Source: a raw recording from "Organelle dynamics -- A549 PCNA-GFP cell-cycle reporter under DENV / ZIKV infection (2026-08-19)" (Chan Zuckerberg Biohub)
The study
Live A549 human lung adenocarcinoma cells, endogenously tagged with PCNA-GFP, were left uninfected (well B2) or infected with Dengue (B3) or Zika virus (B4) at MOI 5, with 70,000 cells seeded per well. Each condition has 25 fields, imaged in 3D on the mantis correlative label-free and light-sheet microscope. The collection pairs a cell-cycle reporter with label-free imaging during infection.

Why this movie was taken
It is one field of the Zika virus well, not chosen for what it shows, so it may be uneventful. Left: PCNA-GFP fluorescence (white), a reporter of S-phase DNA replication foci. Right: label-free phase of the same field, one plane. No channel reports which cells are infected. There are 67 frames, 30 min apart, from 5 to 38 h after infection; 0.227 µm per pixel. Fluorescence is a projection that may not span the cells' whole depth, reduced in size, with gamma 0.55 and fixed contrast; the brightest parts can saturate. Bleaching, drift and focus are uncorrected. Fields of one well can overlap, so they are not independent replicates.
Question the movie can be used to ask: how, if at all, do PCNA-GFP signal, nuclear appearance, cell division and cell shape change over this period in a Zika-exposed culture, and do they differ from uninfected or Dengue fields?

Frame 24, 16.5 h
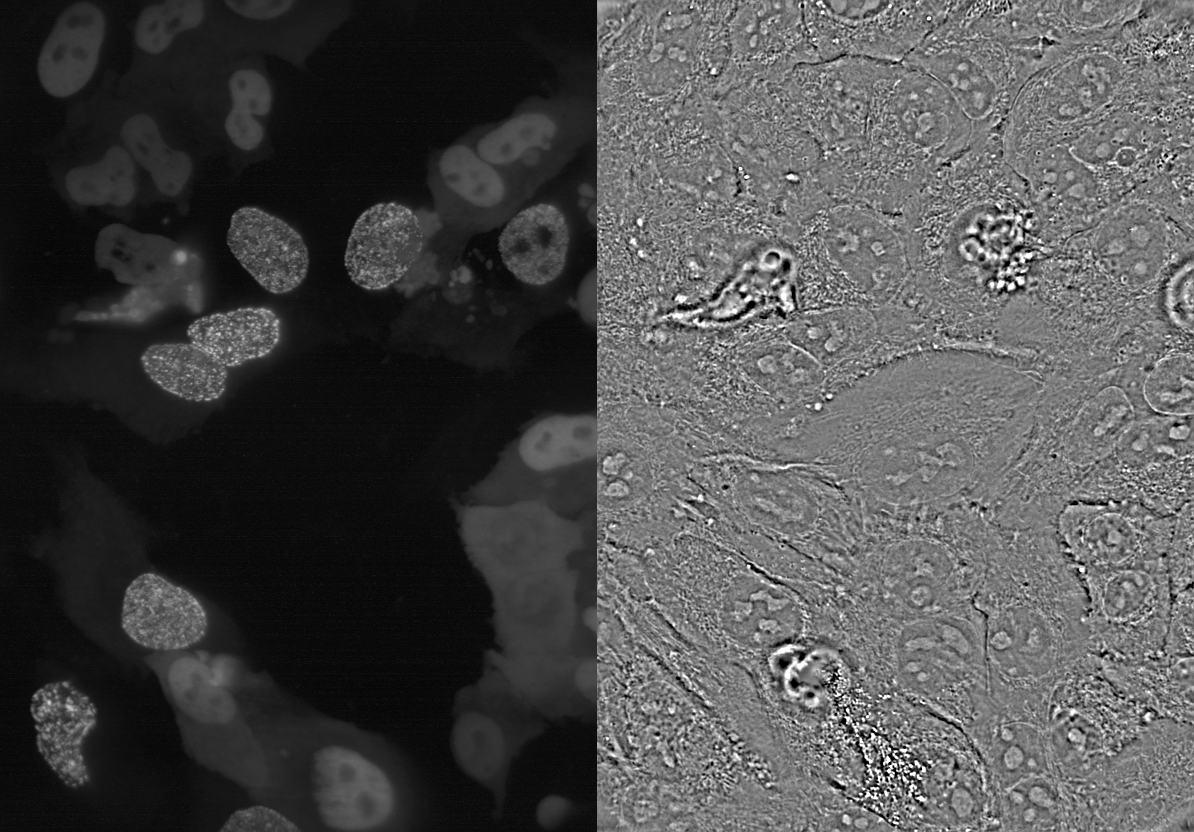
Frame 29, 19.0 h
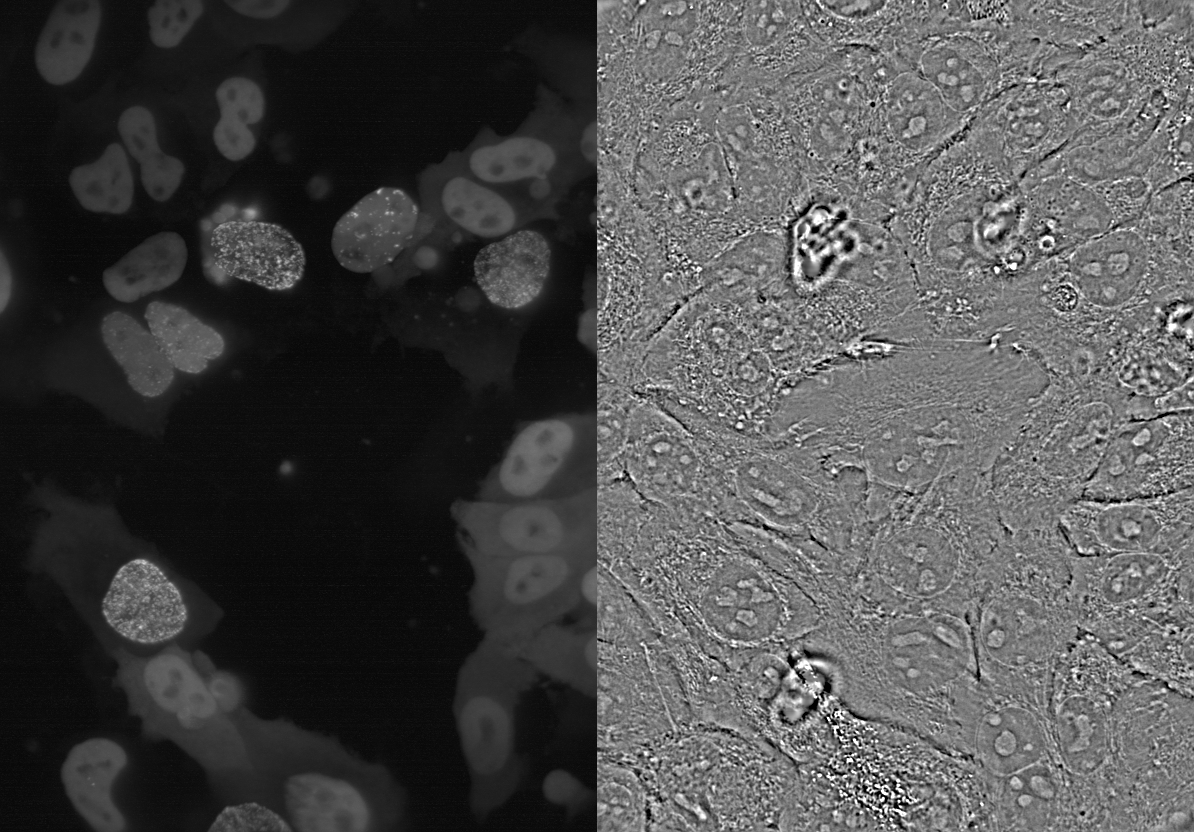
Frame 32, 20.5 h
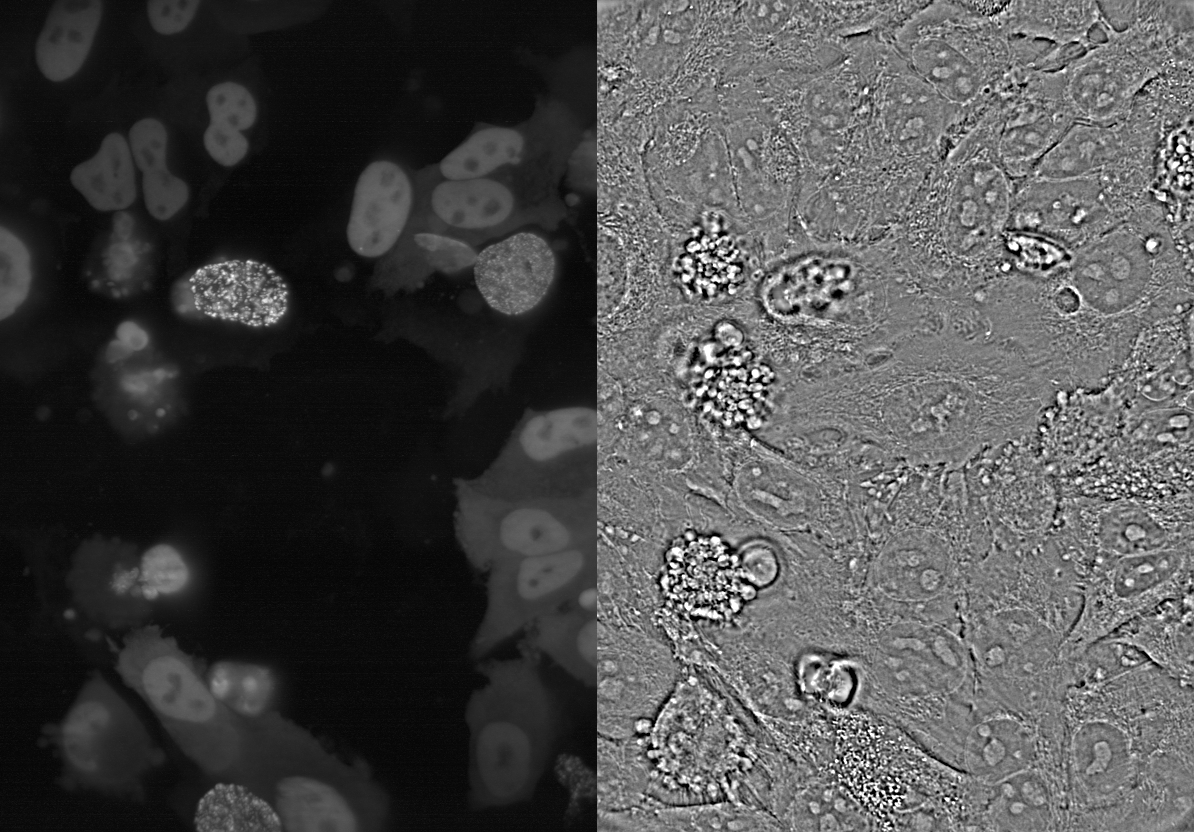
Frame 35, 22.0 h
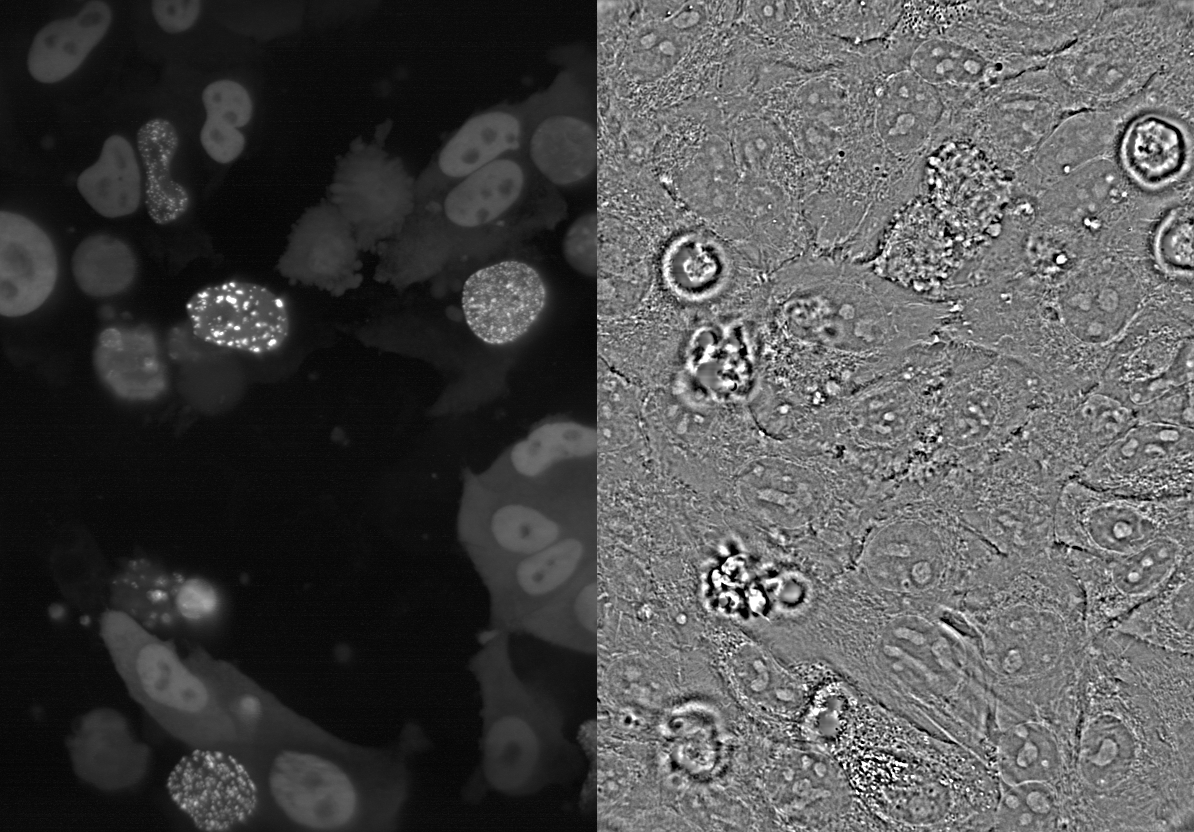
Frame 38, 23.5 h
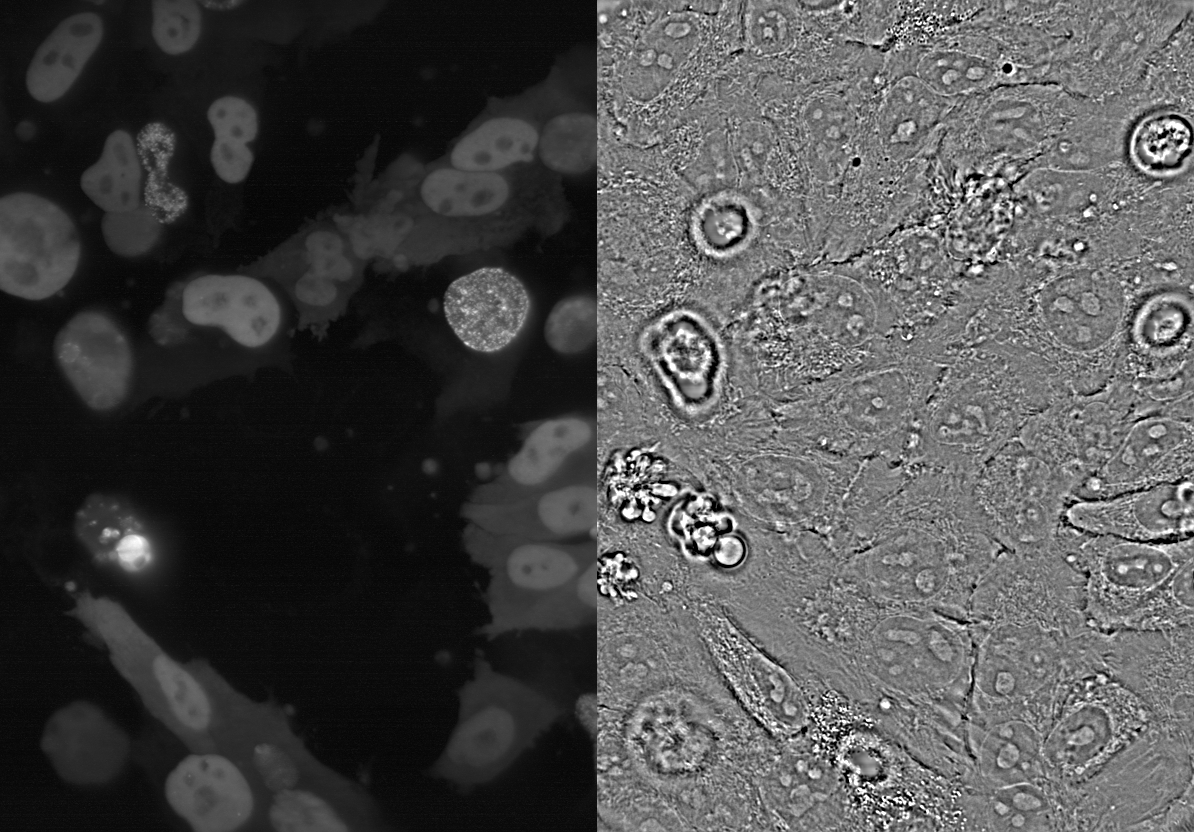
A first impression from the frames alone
Loss of replication foci without large late-S clusters comes before cell collapse. In these cells PCNA goes from many foci to diffuse while the nucleus still looks intact, and collapse follows at once or within about 3 h. One had been in S for only about 1.5 h, so it cannot have finished. Nuclei that passed through large clusters mostly went on to mitosis. Established: PCNA unloads at completion of replication. Inference: here unloading reports aborted synthesis and may be an early, readable predictor of death, possibly before caspase activation. Numbers are small and infection is unlabelled.

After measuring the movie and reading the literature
Some cells lose DNA-copying foci too early
In virus-exposed cultures some cells lost their DNA-copying spots without the normal late stage; in three Zika fields 8 of 12 such cells then died within about five hours, but one recovered, three were still intact when last seen, and most such cells in one dengue field lived on.

First, what is missing: nothing here shows that synthesis stopped, that the cells were infected, or that early focus loss raises the death rate. EdU, viral antigen, caspase label, z-stack and blinded scoring are absent.

A cell copying its DNA shows PCNA as many foci. In uninfected A549 cells S phase normally ends with foci coarsening into bright clusters, then a smooth nucleus. With a focus index that finds visible cases, 17 of 18 uninfected exits reached peak index 0.49-0.66; 8 were checked by eye, 9 by index only. The other, cut by the frame edge, faded without clusters and stayed intact.

Of four cells the reader named in the Zika field, three fit. The abutting pair goes from fine foci (0.34/0.30) to smooth (about 0.09) and collapses at frames 31-32; the right-hand nucleus goes smooth at 38-40 and fragments at 46; the lower-left one gives one frame of warning. The fourth still has foci at 47 and is shrunken at 48: loss and collapse coincide. A fifth, at the top edge, goes smooth at 54 and collapses at 61. Of eight followed nuclei with late clusters, seven entered mitosis and one died.

Over three Zika fields I count 12 cells with early loss or fading. Eight collapsed within about 0.5-5 h. One lost most foci for a single frame, regained them, made late clusters and was intact hours later. Three slow faders were intact when last seen. In one dengue field, five of six followed nuclei stayed intact for about 2-20 h, although the longest only dimmed. Several S-phase cells died with no warning. So 'precedes collapse' holds for some Zika cells; 'predicts death' is not established. Nor is the infection link: 4 of 14 exits in the main movie against 1 of 18 uninfected (one-sided p about 0.10 by hand), one well each.

Artefact: neighbours stay crisp in the same frames and nucleoli stay sharp, so focus, saturation or repeated frames do not explain losses lasting several frames. The projection may not span the nucleus, and the one-frame dips remain exposed to this.

Best reading: a sometimes reversible interruption of replication. Reversible PCNA dissolution is known under hydroxyurea. A PKR/stress-response cause fits in timing but is untested, and Zika did not arrest translation there. No paper accompanies the record; I found no report of this in flavivirus infection in the open literature searched. Next: EdU, antigen and caspase at focus loss, with ISRIB.

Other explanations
1. Focus loss is an early step of dying (caspase or energy failure). For: one-frame warning (lower-left), coincident loss and collapse (main f48), 8 of 12 ZIKV cells dead within 5 h. Against: full recovery in 1 cell, 3 ZIKV and 5 dengue nuclei intact. About 25% as the general cause; likely for the shortest leads.
2. Stall unrelated to virus (light dose, crowding, dying neighbours, interferon). For: one uninfected nucleus did it, and the difference between wells is not established. Against: 17 of 18 uninfected exits normal. About 12%.
3. S phase completed with an inconspicuous late stage. For: the pair had been in S about 11 h; slow faders; edge nuclei; other5 already coarse. Against: other2 left cell was in S only 2-2.5 h; right-hand nucleus re-formed foci. About 8%.
4. Axial shift or projection artefact. The projection may miss part of the depth. Against: nucleoli and outlines sharp, neighbours crisp, loss lasts several frames in most. The one-frame dips (other2 f44, main f42 return) are the most exposed and no z-stack was available. About 5% overall, higher for those dips.
5. Coincidence with a high background death rate: of focal nuclei sampled in other2, 2 of 8 at f26 and 1 of 4 at f38 died within 5 h, the last being one of the early-loss cells. Excess suggestive, not tested.

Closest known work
Nearest opened: PMC11765805 (passages), live PCNA/RPA imaging under hydroxyurea. Same: PCNA foci dissolve into the diffuse pool and re-form on recovery; after combined ATR/ATM inhibition cells die massively, at mitosis. Differs: drug, HeLa/PC3/DU145, no virus. Left as new: spontaneous early loss and return in virus-exposed cultures, with divergent fates.
PMC7366693 (passages): integrated stress response slows forks within 1 h, proposed protective in U2OS; mentions virus defence. No PCNA live imaging, no flavivirus.
PMC10653888 (passages): PKR-dependent eIF2alpha phosphorylation in A549 with DENV4 and ZIKV, after 12 h, peak 24 h; translation arrest with DENV4, not ZIKV. DNA replication not reported in the passages read.
PMC9093132 (passages): ZIKV in neural progenitors, DNA damage without Chk1/Chk2 activation, mitotic catastrophe; not focus loss in S.
Abstract only, not opened: PMC7619400 (PCNA/RFC depletion without checkpoint, S does not finish, cells die), PMC3899331 (HIV Vpr G2 arrest and apoptosis time-lapse), PMC7349056 (ZIKV death in A549 and RIG-I).

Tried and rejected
- First segmentation split late-S nuclei; replaced by grey closing before thresholding.
- Detector false hits removed by eye: debris (main t24, t40; other2 t35, t50), true late-cluster exits with low FI (other2 t54, other9 t52), edge-cut entries (other9 t10, t32).
- Detector misses: slow faders in ZIKV (1 died, 3 intact when last seen) were found by eye. Slow faders were not sought by eye in uninfected or dengue fields, so the comparison is uneven.
- Reappearance search found 1 in main, 1 in other2, 0 in dengue and 0 in uninfected (336 + 295 S-phase nucleus-frames); it missed the weak other5 return.
- Total nuclear signal: uninformative. Field-wide sharpness trace: noisy, not used as proof.
- Normal exits in other2 and other9 were not scored by eye; 0106 exits by index only.
- Not run: blinded fate scoring, hazard test, z-stack check, remaining ZIKV fields (folders other3 and other8 were on disk but outside the five-movie allowance).

